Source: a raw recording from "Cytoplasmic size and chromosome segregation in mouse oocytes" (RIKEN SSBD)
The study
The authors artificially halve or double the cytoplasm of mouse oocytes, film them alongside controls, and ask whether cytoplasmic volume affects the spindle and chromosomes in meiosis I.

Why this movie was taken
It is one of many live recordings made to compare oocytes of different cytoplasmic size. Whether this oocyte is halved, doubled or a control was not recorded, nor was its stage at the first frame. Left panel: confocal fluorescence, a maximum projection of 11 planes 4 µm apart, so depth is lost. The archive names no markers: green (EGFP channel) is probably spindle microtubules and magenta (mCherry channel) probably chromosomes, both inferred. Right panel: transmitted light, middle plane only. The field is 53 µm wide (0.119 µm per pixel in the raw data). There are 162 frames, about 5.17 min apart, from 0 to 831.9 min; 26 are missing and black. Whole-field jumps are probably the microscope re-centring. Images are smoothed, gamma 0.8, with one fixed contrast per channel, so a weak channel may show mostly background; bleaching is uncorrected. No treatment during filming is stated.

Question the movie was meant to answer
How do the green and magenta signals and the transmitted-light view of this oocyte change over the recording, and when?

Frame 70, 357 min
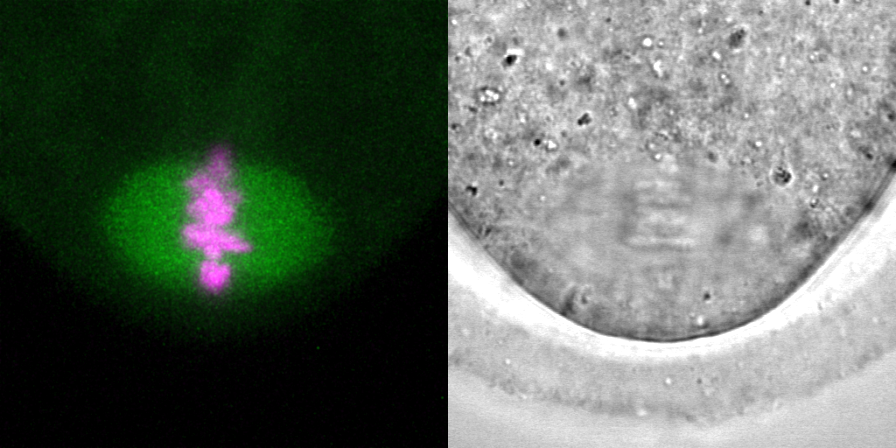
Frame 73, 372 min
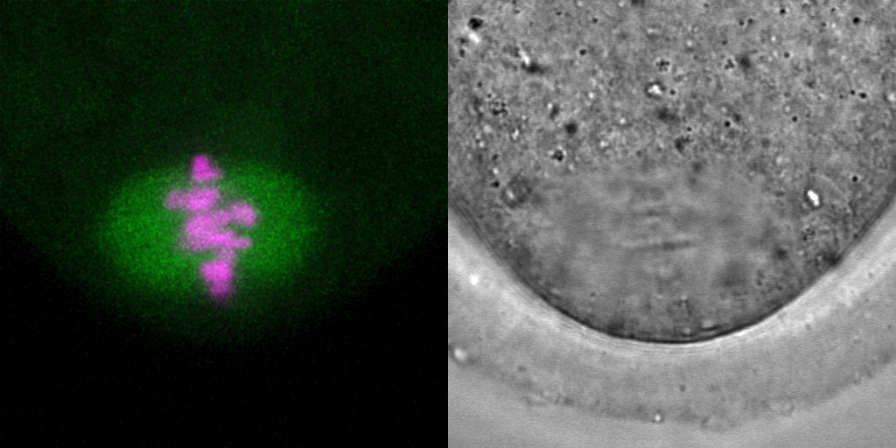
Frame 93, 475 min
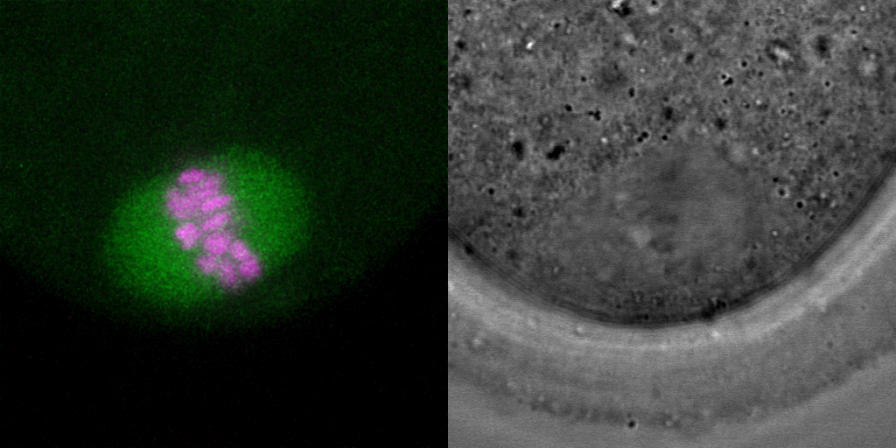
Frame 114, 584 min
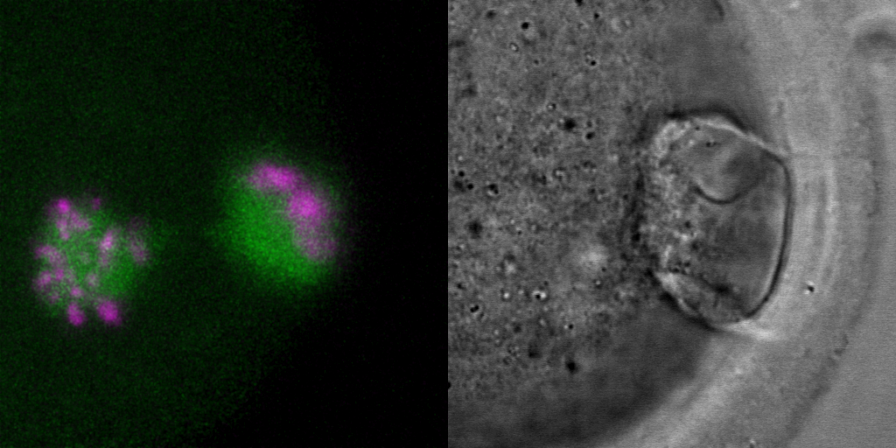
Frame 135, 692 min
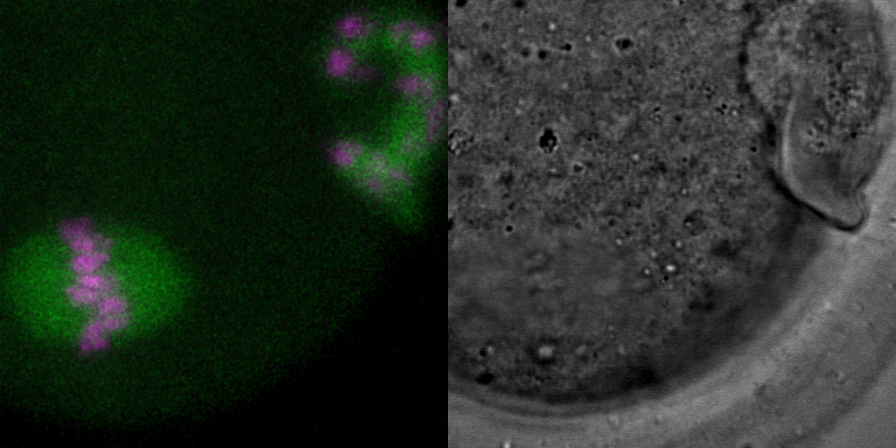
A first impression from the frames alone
Anaphase I begins parallel to the cortex with two cortical bulges, and the spindle swings only afterwards. Seen: the metaphase I spindle lies almost parallel to the visible cortex before anaphase. By 496 min the cortex has a bulge near each chromosome set and a notch facing the midzone. The axis swings by about 50° between 501 and 522 min, and only one side then grows into a polar body. Known: paired bulges followed by rotation are described for meiosis II, while meiosis I is usually shown with one protrusion around a leading pole. Inference: both sets may signal to the cortex at once, with furrow ingression breaking the symmetry. If so, meiosis I can choose which set to discard late, after separation. Whole-oocyte rotation and the single transmitted-light plane are the main weaknesses.

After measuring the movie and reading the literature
Two bulges form before one polar body wins
In this mouse egg cell, and less completely measured in one of three others, the first division starts with the spindle lying flat under the surface, the surface bulges in two places with a cleft between them, and one chromosome set then goes into a single polar body.

Two limits come first. The movies carry no actin or GTPase marker and no 3D membrane data, so mechanism is untested; and granule tracking, the reader's proposed check, failed its positive control inside the oocyte.

In the first meiotic division a mouse oocyte discards half its chromosomes in a small polar body, usually pictured as one protrusion around a leading pole. In this oocyte the late metaphase spindle lies 8-19° from the local cortex tangent. The cortex is smooth at 491 min. At 496 min it carries two bulges with a notch opposite the midzone. At 501-507 min the chromosome axis is 4-8° off tangent; by 512, 517 and 522 min it is 38°, 52° and 54° off. The two sets, equally far from the cell centre at 501 min, end at 16 and 28 µm. The left bulge flattens and the polar body grows on the right.

Whole-oocyte rotation in plane cannot explain this, because it preserves the angle to the cortex. A pure roll in depth fits poorly through 522 min, since the spindle midpoint stays at 0.61-0.70 of the radius. Later the projected angle falls to 31° and rises again, and the midpoint moves inward, so depth motion then is likely. All angles are projections, and about 22° of the change is the spindle moving along the circumference.

One protrusion cut twice by the single optical plane remains possible here. L33 argues against it: spindle 2° off tangent at early anaphase, then two nearly equal bulges with a cleft reaching the cell body, then one shrinks. But L33's axis is already turning when the bulges are first seen (10°), so the order 'bulges, then swing' is measured in one oocyte. L39 shows more than two outlines from an oblique spindle and is only partial. L29 cannot be scored. The count is therefore 2 of 4 for paired bulges and 1 of 4 for the measured swing. The losing bulge flattened in the main movie but may persist as a chromosome-free sphere in L33.

The sequence is established for meiosis II, including stochastic rotation and collapse of the loser. For meiosis I, Wei and colleagues report non-perpendicular spindles with early near-side furrowing, and cite a contested report of rotation from a parallel start. What remains new is the paired bulges in meiosis I, in two oocytes that may be size-manipulated. Whether the discarded set is chosen late is untested.

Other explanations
1. In-plane rotation of the whole oocyte: it leaves the axis-to-tangent angle unchanged, yet this went from 4° to 52°, and the spindle moved round the cell in the opposite sense to the axis turn. Excluded as sole cause in the main movie, <0.03. Whole-field matching gave about 0° for frames 96-101, but inside the oocyte the fits barely beat a scrambled null and the +20° control failed, so this is not used.
2. Out-of-plane roll alone: should bring the spindle toward the projected centre. Its midpoint is at 0.64, 0.70, 0.66, 0.61 and 0.63 of the fitted radius in frames 98-102, then 0.50 by 106. Sole cause about 0.07; a contribution after 103 is likely. One set ending inside and one in the polar body also requires rotation relative to cortex.
3. Display or sampling. The fluorescence is a maximum projection, so angles are projected; the transmitted light is one plane, so one continuous protrusion could be cut twice. In the main movie this is possible (overlapping folds). In L33 the cleft runs to the cell body and the two parts then differ in size. About 0.15 for the main movie's pair, 0.1 for L33. Smoothing and gamma would not create the cleft.
4. Blebbing or micromanipulation: size class unrecorded; L33 and L39 show no obvious zona. The midzone position of the cleft argues against random blebs in main and L33; the extra outlines in L39 argue for some blebbing. Contributor, about 0.25.

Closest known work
NEAREST: PMC6168559 (Wei 2018; opened, passages and Fig. 8 section). Meiosis I mouse oocytes: non-perpendicular spindles (n=14 in its distance comparison, against 16 perpendicular); furrowing at the near cortex about 10 min earlier; if one pole anchored, furrowing was delayed and migration with protrusion gave asymmetric division (n=13, Fig. 8f). It cites an earlier report of a parallel metaphase I spindle rotating through 90° after anaphase, and calls the matter contested. It describes two empty protrusions for meiosis II. LEFT AS NEW: paired bulges with a cleft before the swing in meiosis I, which I did not find in the passages read.
PMC8448345 (Dehapiot 2021; opened, passages): meiosis II; two protrusions, midzone invagination, rotation by stochastic symmetry breaking, collapse of the losing protrusion. Same sequence, different division.
PMC3179692 (Wang 2011; opened, passages): meiosis II cap protrusion, unilateral midzone furrow, rotation.
PMC3690527 (Dehapiot 2013; opened, passages): two Cdc42-GTP protrusions in anaphase II; a cap over segregated homologs in anaphase I.
PMC3256179 (opened): meiosis I symmetric cleavage under cAMP; the passage returned gives no double bulge.
PMC7341875 (abstract only): post-anaphase spindle speed and protrusion.

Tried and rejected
Granule tracking to subtract oocyte rotation: failed its own positive control inside the oocyte in the main movie, and gave no usable fit in L33 or L39 (6-12 inliers); the near-zero values of a check probably reflect the zona. Circle fits after extrusion in L33, and in L39 at several frames, were unusable (residuals above 10 px or runaway radius), so there is no tangent angle there. k-means on metaphase plates gives plate direction, so the green outline was used before anaphase. L29 rejected as a test: sets overlap along the optical axis, although frame 71 shows a folded bleb.

